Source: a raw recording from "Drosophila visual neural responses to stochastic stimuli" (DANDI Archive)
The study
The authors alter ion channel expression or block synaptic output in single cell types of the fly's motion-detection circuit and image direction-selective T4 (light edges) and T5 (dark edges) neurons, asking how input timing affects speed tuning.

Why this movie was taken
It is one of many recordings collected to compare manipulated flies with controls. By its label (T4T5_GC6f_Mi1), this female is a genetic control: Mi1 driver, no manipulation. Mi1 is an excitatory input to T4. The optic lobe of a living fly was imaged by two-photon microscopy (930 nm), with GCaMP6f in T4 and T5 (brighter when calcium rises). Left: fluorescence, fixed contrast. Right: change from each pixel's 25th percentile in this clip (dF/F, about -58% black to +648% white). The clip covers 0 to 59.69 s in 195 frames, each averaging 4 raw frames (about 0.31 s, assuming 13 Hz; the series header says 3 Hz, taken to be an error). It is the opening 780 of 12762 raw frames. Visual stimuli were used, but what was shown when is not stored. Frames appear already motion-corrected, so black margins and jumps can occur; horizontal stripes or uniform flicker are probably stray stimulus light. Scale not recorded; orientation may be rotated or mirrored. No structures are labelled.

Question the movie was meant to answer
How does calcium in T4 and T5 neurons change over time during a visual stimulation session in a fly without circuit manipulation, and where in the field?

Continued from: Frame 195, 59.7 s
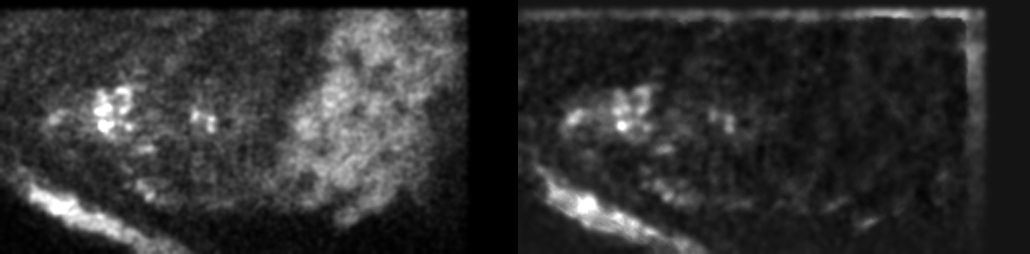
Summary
T4 and T5 neurons compare differently timed inputs to detect moving light and dark edges. From other work, their axons sort into four lobula plate layers by preferred direction (PMC5582866), their cell bodies lie behind the lobula plate (PMC6338461), and depolarisation admits calcium that GCaMP6f reports. In this control fly, small groups of processes in the striated neuropil, probably axon terminals, lit up in turn and then rested. After a brief response at 0.3 to 1.2 s, one kind of large response came at 8 to 13 s, 32 to 38 s and from 56.6 s to the end: paired clusters facing the cell bodies first, then clusters nearer the oblique band, while the band itself rose to between two and three times its resting brightness. A second kind came at 23 to 29.5 s and 46 to 52 s, at partly different sites, with the band silent. A small response at 40.6 to 43.4 s fitted neither. Stray light outside the tissue grew during the first kind and fell during the second, so they probably report light edges driving T4 and dark edges driving T5. Some sites stayed active for over 2 s, so calcium entry was probably sustained or repeated. The dense region, probably cell bodies, rose by about a tenth at most. Brain movement complicates some details.

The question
The movie answers this partly. Calcium rose in local episodes at changing sites and layers of the striated neuropil, separated by near silence, as at 45.5 s. The 33.8 and 59.7 s frames show strong beaded clusters midway through this neuropil and nearer the band; the 47.7 s frame shows the other pattern, with a quiet band. Five other recordings from the dataset, controls and manipulated flies, respond at similar times, near 12, 24, 34 and 47 s, so the timing is set by the stimulus. The movie cannot show which direction of motion drove each site, prove which responses are T4 and which T5, or give speed tuning, because the stimulus is not stored and both types carry the indicator. One control clip also cannot show what manipulation changes.

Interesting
1. The same pattern returned about every 24 s (onsets at 8.0, 32.0 and 56.6 s), with another kind of response between, so the large responses came about every 12 s. Confidence in the timing is high; that light and dark edges alternate is inferred from stray light, with moderate confidence. Test it by aligning all 12762 raw frames with the stimulus log.

2. The oblique band brightened only while the stray light grew, and bands at the tissue edge in three other recordings did the same. It probably holds T4 dendrites in the medulla. Confidence is moderate, because the identity is inferred from position and timing. Image T4-only and T5-only drivers with a calcium-insensitive structural marker, and test light and dark edges separately.

3. Within a response, activity often passed between layers, from the side of the cell bodies toward the band. A single edge moving one way should favour one layer, so the motion may have changed direction, or several directions may have been shown. Confidence is low without layer labels. Map each layer's preferred direction with gratings in the same plane and compare it with the order of activity.

